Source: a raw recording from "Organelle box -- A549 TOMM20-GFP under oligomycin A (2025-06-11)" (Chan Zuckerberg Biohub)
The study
Live, uninfected A549 human lung adenocarcinoma cells, endogenously GFP-tagged at TOMM20 (mitochondrial outer membrane), are given oligomycin A (0.5 or 5 µM), which blocks mitochondrial ATP synthase, or vehicle (DMSO), and imaged in 3D on a spinning-disk confocal starting about 3 h or about 20 h after treatment.

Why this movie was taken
It is one of nine fields of well 03 (5 µM, given 21 h before the first frame), in a collection comparing doses, vehicle and early or late times; it was not chosen for its content. Fields of a well may overlap and are not independent replicates. Top left: TOMM20-GFP; top right: brightfield, one plane; bottom left: nuclear stain; bottom right: merge, GFP green, nuclei magenta. Only 3 frames, at 21, 22 and 23 h after treatment; 0.349 µm per pixel. Cells can move, divide or detach unseen between frames. GFP is a maximum projection that may miss part of the cells' depth; fluorescence is shown with gamma 0.7 and fixed contrast, and the brightest parts can saturate. Bleaching, drift and focus are uncorrected. No untreated or earlier frames are included.

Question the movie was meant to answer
What do the mitochondrial network, the nuclei and cell shape look like 21 to 23 h after 5 µM oligomycin A, and do they change over these frames?

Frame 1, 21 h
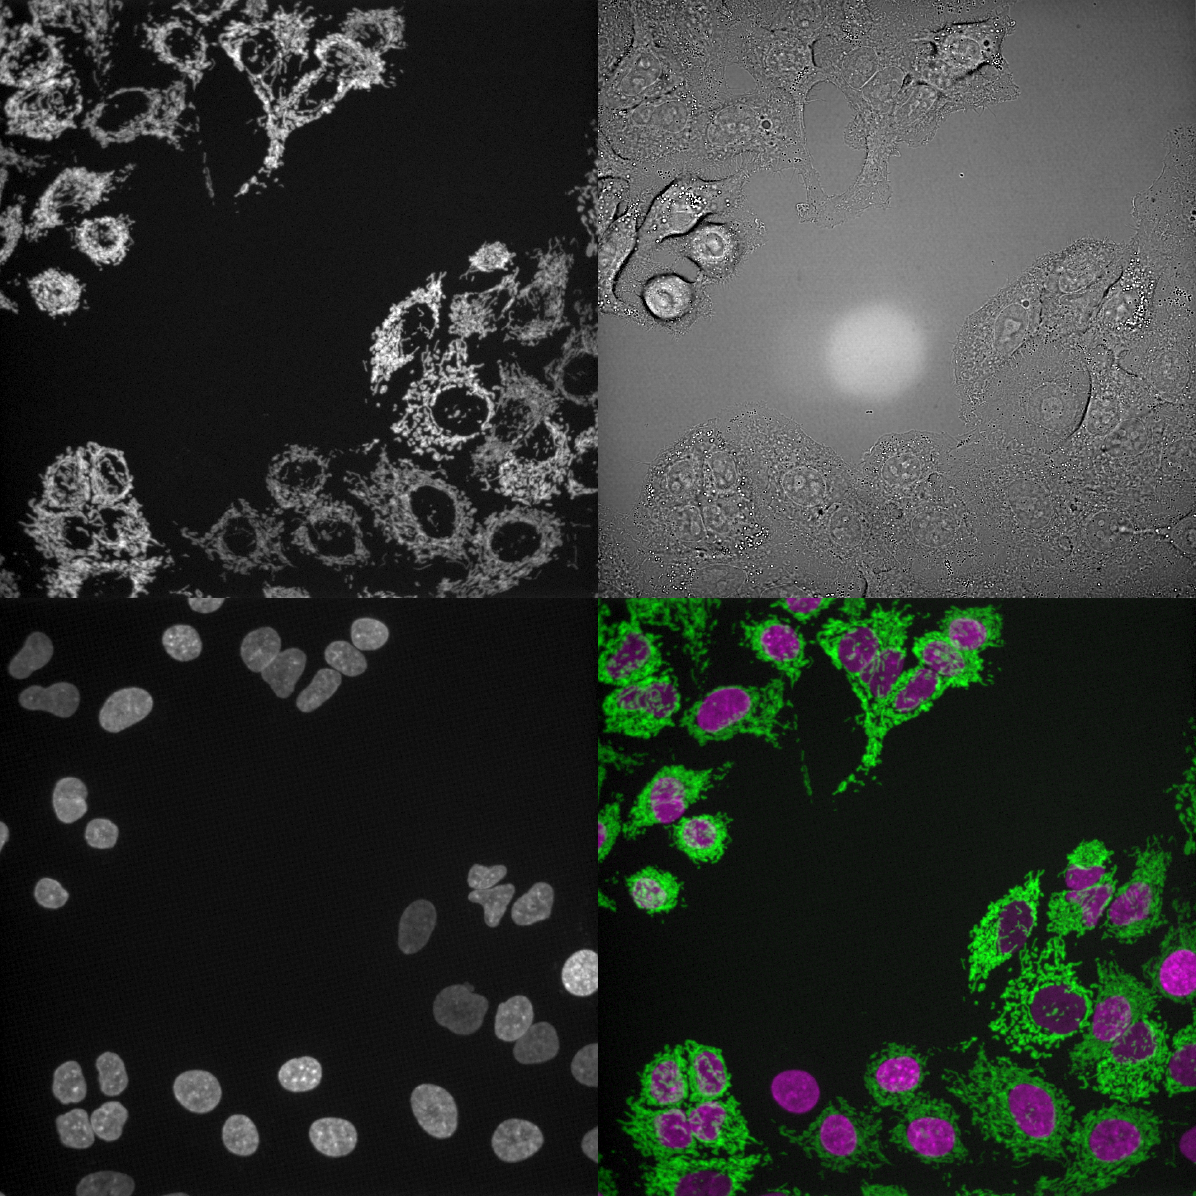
A549 cells normally make ATP both by glycolysis and in mitochondria, where the respiratory chain pumps protons out across the inner membrane and ATP synthase lets them back in to drive ATP production. Oligomycin A blocks that return path, so in other work respiration slows, membrane potential tends to rise and cells lean on glycolysis; prolonged stress can also shift the balance of mitochondrial fusion and fission. TOMM20-GFP marks the outer membrane, so it reports mitochondrial shape and position, not potential or ATP.

After 21 h at 5 µM, most of these cells are still attached and spread, with interphase nuclei and visible nucleoli, so glycolysis is probably sustaining them. Most nuclei are oval, but several are lobed or dumbbell-shaped and the large flat cell bordering the open area has a budded one; vehicle cells have lobed nuclei too. Mitochondria crowd around the nucleus and thin out toward the edge. Many are short rods or grains, clearest in that flat cell, while neighbours keep threads. In the upper group two slender arms carrying mitochondria meet in an arch. Two cells on the left have rounded bodies around small nuclei, ringed by thin lamellae, perhaps stressed or recently divided. One spread cell in the lower group has a nucleus but almost no TOMM20-GFP, probably because it does not express the tag. Vehicle fields at the same hour show similar networks, with connected pieces typically about 2.5 to 2.7 µm long against 2.8 µm here, and similar open areas, so neither the short mitochondria nor the sparse cover can be assigned to the drug.

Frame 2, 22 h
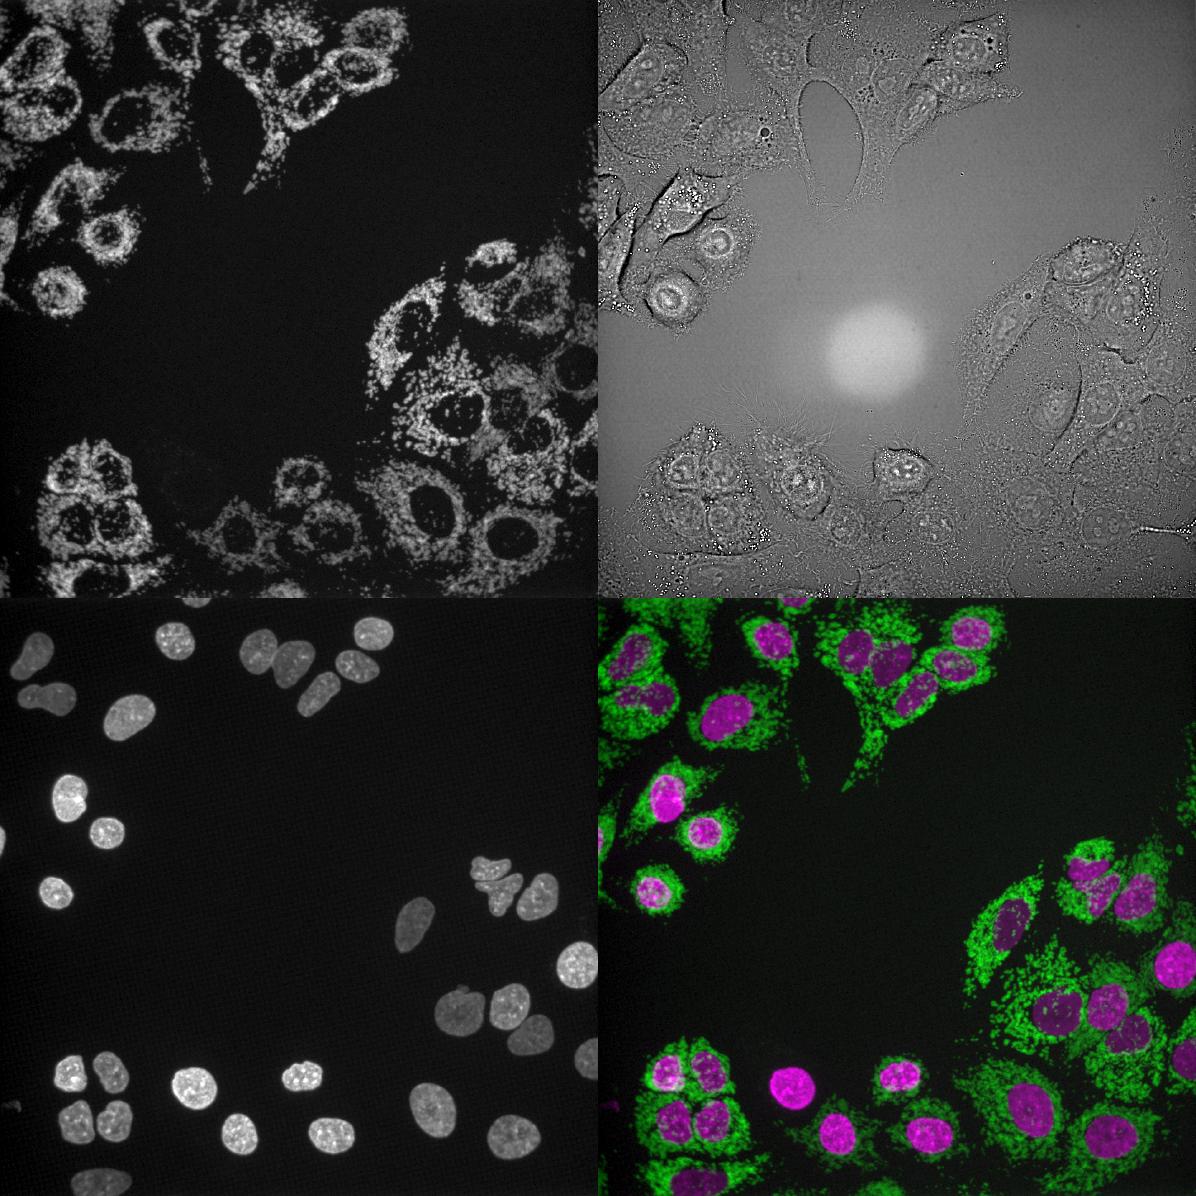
The mitochondria have shifted toward fragmentation across most of the field within an hour. The threads seen in the upper group and along its arm are now mostly short rods and grains, and the large flat cell bordering the open area has become more granular; the typical connected piece is nearly a fifth shorter, which blur would not produce. Fission probably outpaced fusion: in other work, AMPK phosphorylates the DRP1 receptor MFF during energy stress (PMC11451547), and stressed mitochondria activate OMA1, which cleaves OPA1 (PMC11049825). But vehicle fields fragment over the same hour, by about an eighth to a seventh in piece length, so oligomycin is not needed for it; light or handling stress is the likelier shared cause.

Some cells also contracted. The cell lacking TOMM20-GFP pulled in its margin, leaving fine retraction fibres, a lower neighbour shrank around a now notched nucleus, and a cell with a lobed nucleus in the group beside the flat cell thickened. Two kinds of nuclear change are mixed here. The notched nucleus lost a fifth of its area and brightened by a third, which fits compaction. The left-hand nuclei and that of the TOMM20-lacking cell roughly doubled in brightness with little change in area, which points to extra dye reaching the DNA. Most others, including the dim ones, gained much less. No nucleus has broken up, and the two rounded cells remain attached and undivided.

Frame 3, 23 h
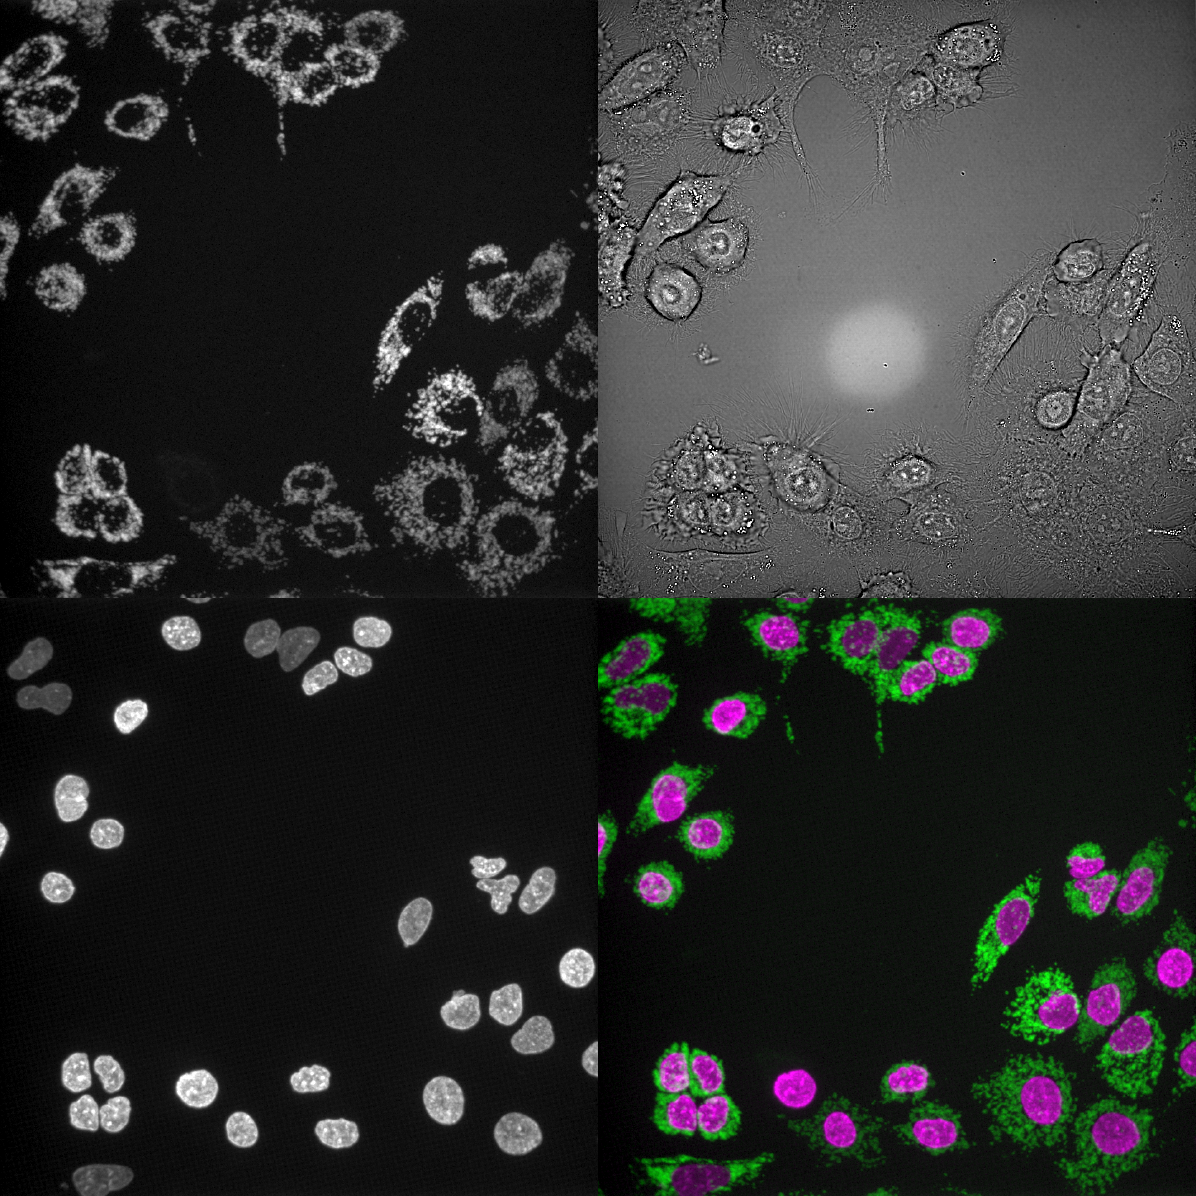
Contraction has now spread to cells that were still broad an hour ago. The upper-left cell with the large oval nucleus and the flat cell bordering the open area have both pulled in sharply, leaving retraction fibres where edges withdrew while some adhesions held. The arch in the upper group has come apart: its two arms no longer meet, and one has narrowed to a strand with a single file of mitochondria. The four-cell cluster is tighter, and the two rounded cells, though still attached, have drawn in their lamellae. Actomyosin tension probably outweighs adhesion, and since myosin needs ATP, these cells have probably not run out of it.

Mitochondria remain granular but are now packed closer, so further fission cannot be judged. The oval nucleus halved its area, from 212 to 107 µm², as its brightness doubled, which fits compaction of the same stained DNA. Extra dye must also contribute: the flat cell's nucleus shrank by over a third but brightened nearly threefold. The left-hand nuclei that had already doubled have levelled off, while four dim nuclei, including the dumbbell-shaped one, stayed dim as they shrank. No nucleus has fragmented. Vehicle cells contract too, strongly in one field and only locally in another, so drug is not required, and phototoxicity or handling stress remains possible. Nuclei brightened more here than in vehicle, by about 1.9-fold against 1.3-fold since 21 h, but this compares single wells.

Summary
A549 cells can make ATP by glycolysis and by mitochondrial ATP synthase, which oligomycin A blocks. TOMM20-GFP reports where the outer membranes are and what shape they have, not potential or ATP. At 21 h most cells were attached and spread, with interphase nuclei, some lobed, and mitochondria gathered around them as a mix of threads, rods and grains. By 22 h threads had given way to short rods and grains across most of the field, probably through fission outpacing fusion. A few cells, including the one almost lacking TOMM20-GFP, had pulled in their margins, and several nuclei had doubled in brightness, most with little change in size. By 23 h contraction had spread to the upper-left oval-nucleus cell, the flat cell beside the open area and the arch of the upper group, leaving retraction fibres. Most nuclei were smaller and brighter, through chromatin compaction in some and extra dye in others. The cells that contracted probably still had ATP for myosin. No nucleus fragmented.

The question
Partly answered. The 21 h frame shows mostly spread cells with perinuclear, mixed threadlike and short mitochondria. The 22 h frame shows widespread fragmentation and the first contraction; the 23 h frame shows more contraction, crowded granular mitochondria and brighter, often smaller nuclei. So the cells do change, although unevenly: several broad cells altered little in outline, while even the two rounded ones drew in their lamellae. Little of this can be credited to oligomycin. Two vehicle fields at the same hours begin with similar networks and also fragment, with connected pieces 16 to 21% shorter by 23 h against 18% here, and one of them contracts clearly. A cause shared by all wells, such as light, dye or handling stress, is more likely, though the movies do not identify it. The nuclear stain rose more in oligomycin fields, about 1.6- to 1.9-fold against 1.3-fold in vehicle, but with one well per condition that is only a hint. Crowding at 23 h hides any further fission.

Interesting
1. Mitochondria became granular by 22 h in cells that contracted only by 23 h, such as the upper-left oval-nucleus cell. Fragmentation may come before contraction, or both may follow one earlier stress; since vehicle cells fragment too, that stress need not be the drug. The order is fairly sure in a few cells, the cause unknown. Wells imaged once, at 23 h, beside wells imaged hourly would test for light damage; DRP1 inhibition would show whether fission is needed.

2. The cell almost lacking TOMM20-GFP contracted among the first, so excitation of the tag is probably not required. Light acting through the nuclear dye or the cell's own molecules remains possible; in other work near-UV light harms cells at far lower doses than blue (PMC12738901), but the dye's excitation is not stated here. Confidence is low, with one cell. Vehicle and drug wells with and without dye, at several light doses, would help.

3. Nuclei took up stain at different times. The left-hand ones doubled by 22 h with little change in area, then levelled off; most others rose only by 23 h, and four, including the dumbbell-shaped one, stayed dim. This pattern favours a change in dye entry or export, added to compaction in cells such as the oval-nucleus one. If the dye is Hoechst-like, the ABCG2 transporter could export it (PMC5381900), and low ATP might slow that export; this is a guess. A tagged histone and an ABCG2 inhibitor, in drug and vehicle, would separate these.

